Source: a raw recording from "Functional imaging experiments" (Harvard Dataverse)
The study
27 tethered flies expressing GCaMP6s and tdTomato in one mushroom body output neuron type (MBON03, MBON04 or MBON22) were each imaged in five 5-minute trials, apparently to compare activity before, during and after a second, freely moving fly was present, in single- and group-housed flies.

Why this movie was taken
This fly was single-housed and never given a second fly (inferred from "iso-alone"), so it serves as a comparison. This is epoch 4 of 5, alone, 1 h after epoch 3. Single-plane two-photon imaging of MBON03 (MBON-beta'2mp) neurites in a head-fixed adult female on an air-supported ball. Top, green: GCaMP6s. Middle: its dF/F, black (0 or less) to pale yellow (2.5 or more); F0 is each pixel's 20th percentile in this movie, with dim pixels damped. Bottom, magenta: tdTomato, calcium-insensitive. 300 frames, 1.00 s apart, 0 to 300.6 s, each the mean of 8 raw frames; 0.311 µm/pixel. Aligned and smoothed; edges may be filled by reflection. No timed stimulus; walking not shown. Focal drift, deformation and bleaching are uncorrected, so changes shared with tdTomato may not be calcium. The authors excluded the first minute, when scanning onset appeared to affect fluorescence.

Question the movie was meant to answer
Does GCaMP6s signal in MBON03 neurites change over five minutes in a fly that is alone, when and where, and independently of tdTomato?

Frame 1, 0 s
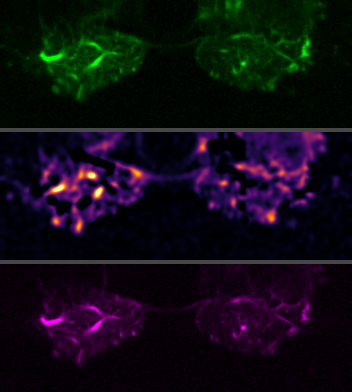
The MBON03 neurons are at an unsettled baseline, and this frame cannot yet show whether they are active. From other work, these glutamatergic output neurons collect input from Kenyon cells in the β'2 compartments at the medial tip of the mushroom body β' lobe, where dopamine neurons adjust synaptic strength, and carry the result to neighbouring protocerebral neuropil. Spiking and synaptic input admit calcium, which GCaMP6s reports with a slow decay, so one-second averages merge brief bursts. The experiment asks how much this output fluctuates on its own in a single-housed fly with no companion.

The neurons fill two arbors, one on each side of the midline, with thick branches, fine neurites and bouton-like swellings; a thin neurite crosses between them. tdTomato marks nearly the same branches, so the brightest GCaMP6s there largely reflects neurite thickness and indicator amount. Faint processes beyond one arbor are relatively stronger in GCaMP6s, perhaps from higher resting calcium or expression.

High dF/F is patchy, with hot spots beside black gaps on or near thick branches. That pairing probably means the neurites sit slightly displaced from their usual position in this recording, and scanning onset may add to it. Calcium release confined to those spots remains possible but unproven.

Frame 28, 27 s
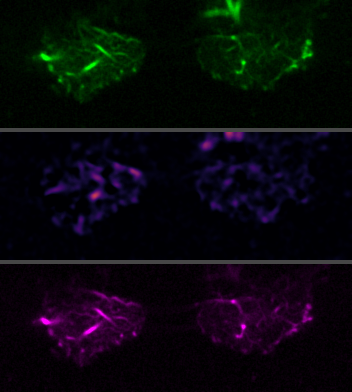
MBON03 calcium probably falls from an early high and then rises once more in both arbors, although the largest change in the images is a shift of the neurites themselves. Between 9 and 10 s thick branches change shape in both GCaMP6s and tdTomato. The curved midline-crossing neurite fades in both, and a second, straighter one becomes visible beside it. The brain has therefore probably moved in depth, perhaps with the fly's own movement. The early hot spots and gaps largely disappear with this shift, which supports displacement over local calcium release.

Within a nearly constant plane, GCaMP6s jumps by 22 to 29% from 0 to 1 s, then falls by about as much by 9 s, while tdTomato changes far less. The same early jump and decline appear when scanning starts in two other sessions of this fly, so scanning onset, acting on the neurons or the indicator, is a likelier cause than a spontaneous burst. A later rise peaks at 20 to 22 s in both arbors and is gone by 27 s, without a matching tdTomato swing. Its spread across many neurites on both sides suggests shared input, or coupled firing, of the two MBON03 neurons. The GCaMP6s-rich process beyond one arbor sits at the image edge, so its brightening is not reliable evidence of activity.

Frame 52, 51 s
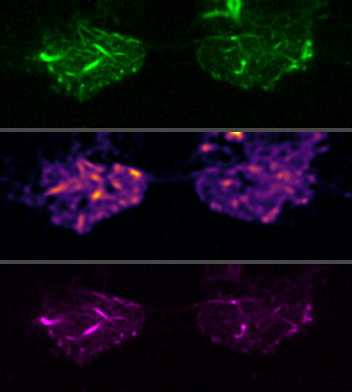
The MBON03 neurons are now producing repeated calcium transients shared by both arbors. GCaMP6s dF/F peaks at 34 to 35 s, first and more strongly in the arbor with the thick lateral branch, eases by 39 s, rises again to 43 s, is nearly gone by 49 s and climbs steeply by 51 s. tdTomato moves only about a seventh as much, as expected if a little GCaMP6s light leaks into its channel. This strengthens the earlier case for activity, since neither movement nor a one-time scanning-onset effect readily explains it. Three rises are too few to establish a rhythm.

At 51 s the calcium rise fills the fine neurites, extends to processes beyond one arbor and faintly includes the midline-crossing neurite. Such breadth suggests bursts of firing driven by common input, perhaps from Kenyon cells or linked to the fly's behavioural state; coupling between the two sides is also possible. Each fall over several seconds probably reflects calcium clearance after firing drops.

A few spots stay high even at 47 s, and tdTomato branches shift slightly by 51 s, so local hot spots may still partly reflect displacement.

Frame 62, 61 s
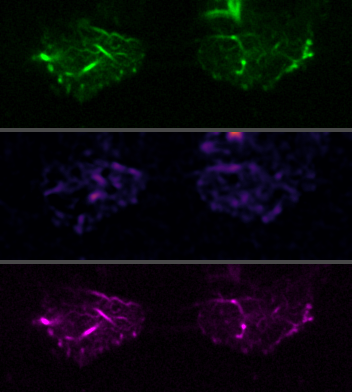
The MBON03 neurons extend their shared transient for several more seconds, then return close to baseline. GCaMP6s dF/F spreads more evenly through the fine neurites of both arbors and peaks near 54 s, so the signal at 51 s was not yet the crest. It eases from 56 to 59 s and drops further by 61 s, when the processes beyond one arbor and the midline-crossing neurite also fade. tdTomato shows no comparable loss, so falling calcium best explains the decline.

The slow decline probably reflects firing that tapers off, with GCaMP6s decay drawing it out; the last drop would then follow a near-stop in firing. The similar timing on both sides again favours shared drive or coupling, although its source remains unknown.

A curved branch becomes clearer in both GCaMP6s and tdTomato at 61 s, so a slight depth shift may exaggerate the last drop. Blurring or displacement at 53 s likewise makes the local patches then unreliable.

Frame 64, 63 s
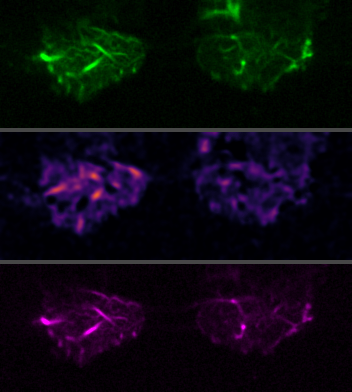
The MBON03 neurons finish clearing calcium from the last transient, then probably begin a new one within about a second. Between 61 and 62 s GCaMP6s dF/F falls further in both arbors while the plane stays nearly constant, which supports a real calcium decline continuing after the small shift noted at 61 s. By 63 s it rises through the fine neurites on both sides, more strongly in one arbor, without comparable tdTomato brightening. Such a steep rise fits a renewed burst of firing, and it falls after the first minute that the authors excluded.

The neurites also shift at 63 s: a thick lateral branch lengthens and a curved branch on the other side fades in both markers. Hot spots beside black gaps, and the altered process beyond one arbor, therefore probably reflect displacement, which could also exaggerate the side-to-side difference. A fly movement that accompanies the firing would explain both changes, but walking is not shown.

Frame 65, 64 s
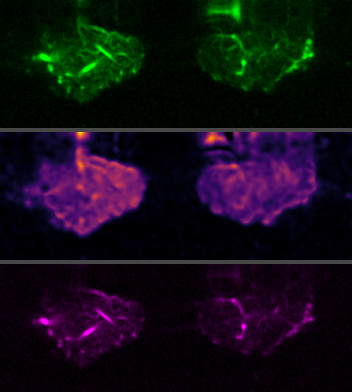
The MBON03 neurons carry the new calcium transient upward within a second, and it now fills both arbors. GCaMP6s rises through the fine neurites and small swellings on both sides, to about 80% above its level two seconds before, while tdTomato brightens by only about a tenth, little more than leaked GCaMP6s light would give. The curved branch lost at 63 s returns in both markers and the lateral branch shortens, so the neurites are probably back near their usual plane. Most hot spots and black gaps disappear with that return, which supports displacement as their cause, yet the broad rise remains and grows. That strengthens the case for renewed firing at 63 s, probably with calcium still entering faster than it is cleared.

One arbor stays stronger, especially in its half nearer the midline, so the side-to-side difference is not wholly due to the earlier displacement. Unequal drive or a residual depth difference could explain it. The bright streaks beyond both arbors reach the image edge, where filling makes them unreliable as calcium signals.

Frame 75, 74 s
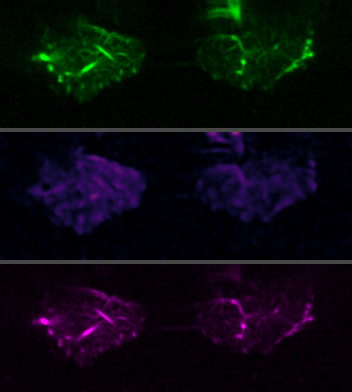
The MBON03 neurons now let the transient subside over about 8 s, leaving calcium in both arbors well below its crest but still raised. GCaMP6s dF/F stays near its crest until about 66 s, then falls stepwise through the fine neurites on both sides to about a third of the crest, above the low reached before this burst. tdTomato shows no comparable loss. The thick branches look much alike at 64 and 74 s, so falling calcium best explains the difference. This decline outlasts the drop between 35 and 39 s, which suggests that firing tapers off rather than stopping at once, with slow GCaMP6s decay blurring the course.

The two sides fall together, again favouring shared drive or coupling. One arbor remains somewhat stronger, but the gap narrows as the transient fades, so part of it may be a larger response there.

Its persistent hot spots, and the patchy gaps in both arbors at 72 s, largely vanish by 74 s as the neurites settle back. They therefore probably reflect displacement, not local calcium release.

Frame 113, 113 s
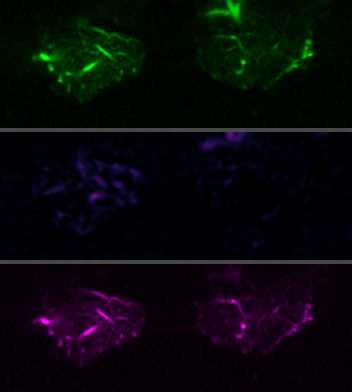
The MBON03 neurons go through two multi-peaked episodes of probable burst firing, with a quiet period between them. Calcium keeps falling to 80 s, then GCaMP6s dF/F jumps in both arbors at 82 s and peaks at 86 s. It is near baseline from 93 s and lowest at 101 s, jumps again at 102 s and peaks at 108 s, then is low by 113 s. tdTomato follows only weakly, about as much as leaked GCaMP6s light would give, which supports calcium changes well beyond the excluded first minute.

Both sides start and peak together, but the arbor with the thick lateral branch is stronger throughout. In both episodes the other arbor dips between peaks, at 84 and at 104 to 105 s, while the lateral-branch arbor holds its calcium. Shared drive with unequal strength or persistence would fit, although a difference in depth could contribute.

The neurites jolt at 99 to 100 s, changing shape in both markers just before the second episode, so the fly may have moved then. Streaks in the stronger arbor at 93 and 113 s could be slower-clearing branches or small depth shifts; those at 99 s, beside black gaps, fit displacement.

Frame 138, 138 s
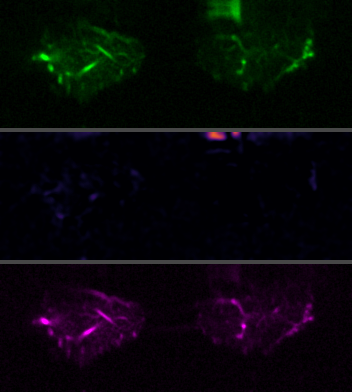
The MBON03 neurons produce a modest, prolonged calcium transient in which the two arbors trade dominance. GCaMP6s dF/F creeps up from 113 to 117 s mainly in the lateral-branch arbor, while the other has only weak patches. At 118 to 119 s the curved-branch arbor jumps by about 40% just as its partner falls; by 121 s the partner has recovered and is the stronger. Both stay filled to about 126 s. The lateral-branch arbor then dims sooner, so by 130 s the other is stronger again, before both reach baseline by 133 s and stay near it at 138 s. tdTomato shows no matching reversal and the plane stays steady.

Opposite changes within a second or two weaken a picture of shared drive with merely unequal strength. Common input may still recruit both sides, but each probably adds its own input or firing, and any coupling is loose. Different calcium clearance could prolong the later side at 130 s, but would not explain alternating rises.

Streaks nearly vanish at 134 s and faintly return at 138 s, so small shifts may contribute to them. Brightening beyond the curved-branch arbor lies in edge-filled tissue and is unreliable.

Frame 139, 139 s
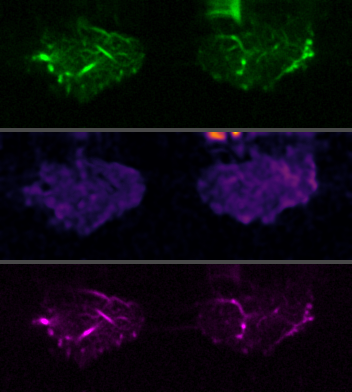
The MBON03 neurons switch from near baseline to a new calcium transient in both arbors within about a second. GCaMP6s dF/F was almost flat at 138 s and now fills the fine neurites and marginal swellings on both sides. tdTomato shows the same main branches without a comparable brightening, so movement alone is unlikely to explain the rise. A fresh burst of firing fits best, although calcium entering through synaptic input could contribute.

Both sides have risen within the same one-second sample, unlike the staggered start at 117 s. This favours a common trigger or coupling for this event, but delays shorter than a second would be hidden. The usually weaker arbor now responds slightly more, especially in its lateral half, so the stronger side is not fixed. The balance of input or excitability probably varies between bursts.

The midline-crossing neurite is slightly clearer in tdTomato, so a small depth shift may affect the local pattern.

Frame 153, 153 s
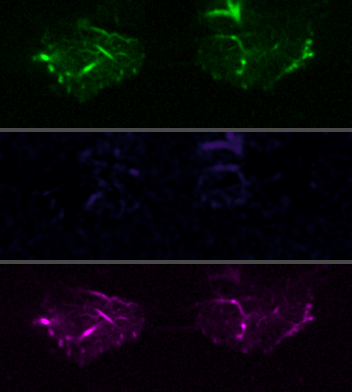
The MBON03 neurons extend the transient, dip, probably fire a second burst, and then fall to about baseline. GCaMP6s dF/F climbs further in both arbors by 141 s, drops unevenly by 144 to 146 s, rises again at 148 s, subsides at 151 s and almost vanishes by 153 s. tdTomato keeps much the same branches and brightness, so changing calcium best explains the sequence. The second rise begins before calcium has cleared, so the bursts partly merge.

The two sides share these bursts, but the usually stronger arbor fades sooner at 144 s and again at 151 s, as it did at 130 s. This recurring lag suggests longer firing or slower calcium clearance on the other side, alongside shared drive. At 148 s the usually stronger arbor leads again, so the balance does change between bursts.

The curved branch stands out at 144 and 151 s and stays faintly visible at 153 s. Slower clearance there is possible, but a slight depth shift could also contribute.

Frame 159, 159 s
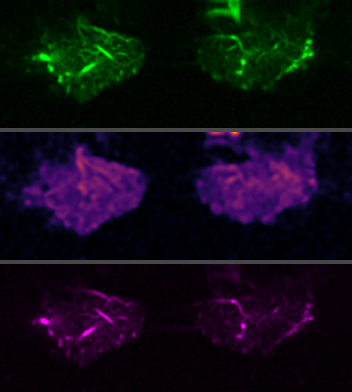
The MBON03 neurons build a weak, uneven calcium rise and then probably fire a strong burst that fills both arbors. GCaMP6s dF/F creeps up from 154 to 156 s, mainly in the arbor with the thick lateral branch, stays modest at 158 s, then about doubles through fine neurites and marginal swellings on both sides by 159 s. tdTomato brightens only slightly, so a calcium rise best explains the jump. The weak phase could be sparse firing or subthreshold input on one side, with a common trigger then recruiting both to similar strength.

The neurites shift briefly at 157 s: the lateral branch lengthens and the curved branch opposite fades in both markers, much as at 63 s, making that frame's hot spots and gaps unreliable. A burst follows about two seconds later, as one followed the jolt at 99 s. This allows a link to the fly's behaviour but does not establish it, since other bursts, such as that at 139 s, began in a steady plane. One upper branch now stands out in GCaMP6s but not tdTomato; its local calcium or a residual depth shift could explain that.

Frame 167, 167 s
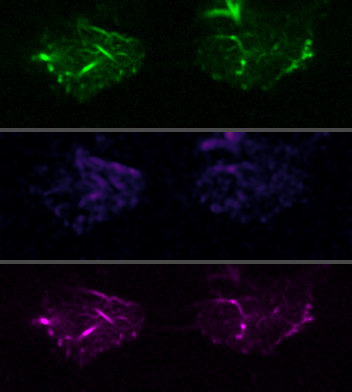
The MBON03 neurons keep calcium high for about five seconds, with a brief dip and probable renewed firing, then let it fall close to baseline. GCaMP6s dF/F stays high at 160 s, drops at 162 s, recovers in both arbors by 163 s, holds at 164 s, then falls steeply through 166 and 167 s. tdTomato keeps similar branches and nearly steady brightness, so changing calcium best explains the sequence. The quick final drop suggests that firing nearly stopped, rather than tapering as it did after 66 s.

The arbor with the curved branch dips more at 162 s and is slightly weaker at 167 s, so its slower fading at 144 and 151 s is not a fixed property. This favours burst-to-burst differences in drive over consistently slower clearance, since tdTomato shows the same plane throughout. In the other arbor, the upper branch noted at 159 s brightens and dims with its neighbours while tdTomato stays steady, which supports calcium there over a lasting depth shift.

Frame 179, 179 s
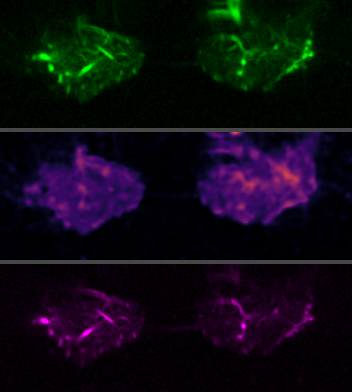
The MBON03 neurons fall silent, or nearly so, for about six seconds and then probably fire a strong burst that refills both arbors. GCaMP6s dF/F keeps draining at 169 s, is almost gone by 171 s and stays flat through 177 s. GCaMP6s itself still drops by about a fifth from 171 to 176 s while tdTomato changes by only 1 to 2%, so calcium is probably still clearing below F0, and the earlier bursts had not let it reach its floor. It then jumps in both arbors at 178 s and fills the fine neurites by 179 s, without a comparable tdTomato rise, so changing calcium best explains both the lull and the abrupt rise.

The last signal at 169 s lingers mainly along thicker branches of the arbor with the thick lateral branch, in its medial half, while tdTomato stays steady, which favours slower local clearance over displacement there.

The new burst is stronger in the arbor with the curved branch, especially its lateral half, as at 139 s. That repeat suggests some bursts favour this side through different input or excitability. Upper branches blur slightly in both markers at 179 s, so a small shift may shape the finest hot spots.

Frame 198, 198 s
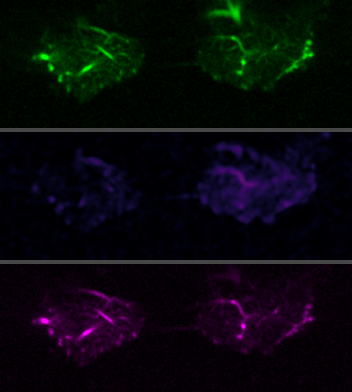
The MBON03 neurons hold calcium above baseline from 178 to 197 s, probably through repeated or sustained firing whose strength differs between sides. GCaMP6s peaks in the curved-branch arbor at 180 s and in its partner at 181 s. The sides then move in opposite directions: the curved-branch arbor halves by 183 s, then rebounds by about a third to 186 s while the lateral-branch arbor falls. tdTomato follows neither by more than a few percent, and the plane is steady.

The neurites jolt at 190 s, changing branch shape in both markers and leaving hot spots beside gaps. When they return at 191 s both arbors are brighter than at 189 s, the curved-branch arbor more so, and it rises slightly again to 194 s while its partner does not. By 198 s the lateral-branch arbor is near baseline but its partner stays modestly elevated.

These opposite and one-sided changes suggest extra input or firing on each side, since slower clearance cannot make calcium rise again. Dominance has now passed to the curved-branch side for most of this interval, so neither side leads consistently. The burst after the jolt could accompany a fly movement, but walking is not shown.

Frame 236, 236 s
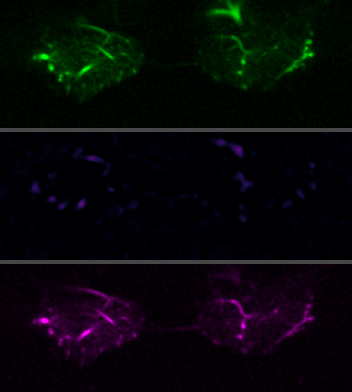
The MBON03 neurons fall silent, fire a strong burst on both sides, and then produce a second, weaker shared transient and a one-sided one. The curved-branch arbor clears last, holding a trace to 204 s, several seconds after its partner. GCaMP6s then rises in both arbors at 208 s and peaks at 212 s at about twice its trough level, while tdTomato gains only about 12%, so changing calcium best explains the burst.

The curved-branch arbor rebounds slightly at 216 s while its partner does not, and both are near baseline by 221 s. A shared transient follows at 223 to 226 s, filling fine neurites on both sides at somewhat more than half the earlier strength. At 233 s calcium rises almost only in the lateral-branch arbor, mainly in its medial half, while tdTomato rises only slightly and similarly on both sides. Such a one-sided event suggests weak separate input or sparse firing.

From 228 s, thick branches and swellings stand out on both sides and persist at 236 s, when the fine neurites are at or below F0. The straighter midline-crossing neurite becomes clearer in tdTomato at the same time, favouring a depth shift, although lasting local calcium remains possible.

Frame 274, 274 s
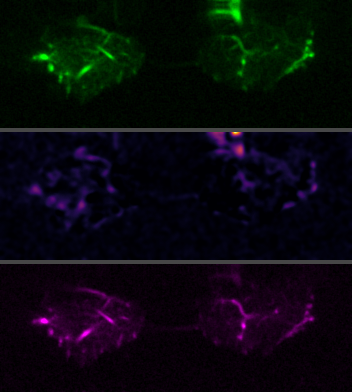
The MBON03 neurons keep producing shared calcium transients, each weaker than the earlier strong bursts. GCaMP6s rises from 237 s, first in the lateral-branch arbor, and at 238 s fills both arbors, about 45 to 55% above its level two seconds before, while tdTomato gains less than 10%. It clears by 243 s. A second transient climbs from 248 s, starting in the same arbor, and evens out between the sides by 250 to 253 s. By 255 s that arbor is near baseline while its partner keeps a faint, diffuse signal, another sign of partly separate input or firing. A third and smaller rise, again favouring the lateral-branch arbor, runs from 270 to 274 s.

The thick-branch spots largely disappear at 248 to 249 s, as calcium fills the arbors and the midline-crossing neurite dims in tdTomato, and they return afterwards. This favours a recurring depth shift over lasting local calcium. The spots at 239 and 261 s, beside black gaps, probably have the same cause, and the edge-filled process is unreliable.

Rises measured over the preceding few seconds are little affected by bleaching, so the bursts are probably weaker, not merely dimmer.

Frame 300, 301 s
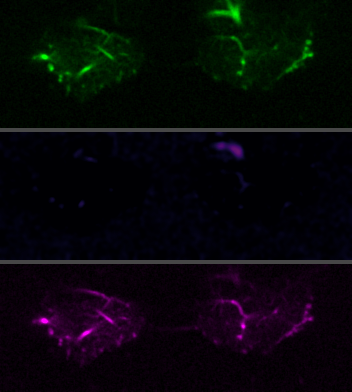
The MBON03 neurons end the recording with only weak calcium transients between quiet spells. At 280 s GCaMP6s dF/F spreads diffusely through the fine neurites of the lateral-branch arbor, with less in its partner. Over 283 to 285 s the balance reverses and the curved-branch arbor carries most of the signal; by 287 s it is gone. tdTomato does not brighten to match, so sparse firing or subthreshold input that differs between sides fits best, further evidence that each side has partly separate drive.

The neurites shift at about 287 to 290 s and again at 295 s. By 298 s both arbors brighten together, mainly in their lateral halves, by about 20 to 25% over four seconds against a few percent in tdTomato. Weak calcium entry on both sides is therefore likely, although displacement probably shapes its patchiness. Both are flat at 292 s and nearly so at 301 s, and the edge-filled process remains unreliable.

Over five minutes, this lone fly's MBON03 calcium fluctuates far more than tdTomato, in mostly shared bursts of unequal strength. After the burst at 212 s, shared transients continue but weaken. Reduced input or a quieter behavioural state could explain this; bleaching against a whole-movie F0 exaggerates the decline but does not account for the smaller fractional rises.

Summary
MBON03 neurons read Kenyon cell output in the β'2 compartments, where, from other work, dopamine adjusts synaptic strength. Their firing and synaptic input admit calcium, which GCaMP6s reports with a slow decay. In this lone fly, the two arbors repeatedly filled with calcium and emptied, probably through bursts driven by common input or coupling.

GCaMP6s began high and fell over the first 15 s, as when scanning starts in two other sessions of this fly, and the neurites shifted at 9 to 10 s. Shared transients then peaked near 21, 34, 43, 54 and 64–66 s, and again at 86, 108, 140, 148–150, 159–163, 180, 191 and 212 s, with a weaker, alternating one at 118–126 s. The gaps, about 8 to 23 s, show no clear rhythm. Near-silent lulls intervened, notably 171–177 and 205–207 s. The sides often differed: the lateral-branch arbor led at 117 s, the other at 119 s, and the curved-branch arbor rose alone at 183–186 s.

After 212 s, activity continued but weakened: shared transients at 226, 238, 250–253, 271–273 and 298 s, a one-sided rise at 233 s, and one that passed from side to side at 280–285 s. Both arbors were nearly flat at 301 s.

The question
Yes, for this one fly. MBON03 GCaMP6s changes while it is alone, well after the excluded first minute. From 177 to 180 s it rises by 124 and 164% in the two arbors, and from 138 to 140 s by 64 and 103%, while tdTomato gains only 10 to 18%. tdTomato is not fully independent: it follows every burst at about a sixth of the fractional size. That share is the same in units of added light on bright and dim neurites, as a small leak of GCaMP6s light would give, so it need not mean movement.

When and where: both arbors usually change within the same second (correlation about 0.86 after the first minute), but opposite changes at 117–119 and 183–186 s show they can also differ. Fine local patterns are less certain, because hot spots and gaps at 0, 63, 99 and 190 s accompany displaced branches. The late weakening is probably real, since rises over a few seconds also shrink, but two other sessions of this fly lack it, so it is not a regular feature. Without walking data, the cause of the bursts remains open.

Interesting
1. The arbors share bursts, but which side is stronger changes within seconds. Common drive may be combined with separate input to each side. I am moderately confident, since tilt could contribute. Volumetric imaging with voltage recording, while silencing one side, would test it.

2. Branches shift in both markers at 63 s as calcium rises, and at 99, 157 and 190 s one to three seconds before a burst. MBON03 firing may accompany fly movement. Confidence is low: other shifts had no burst after them, many bursts began in a steady plane, and the pairing is no closer than chance could give. Synchronised ball tracking and event-triggered averages, compared with a calcium-insensitive control, would test it.

3. Two separate neurites cross the midline. A curved one dominates before 10 s and a straighter one later, and both are visible together for much of the recording. This fits other work: there is one MBON03 per hemisphere, with its dendrite in the opposite β' lobe and axon branches on both sides (PMC4273437). Each arbor may thus belong to the neuron whose cell body lies opposite. I am confident there are two neurites, but not of which is dendritic trunk or axon. A tdTomato depth stack or single-cell labelling would decide.

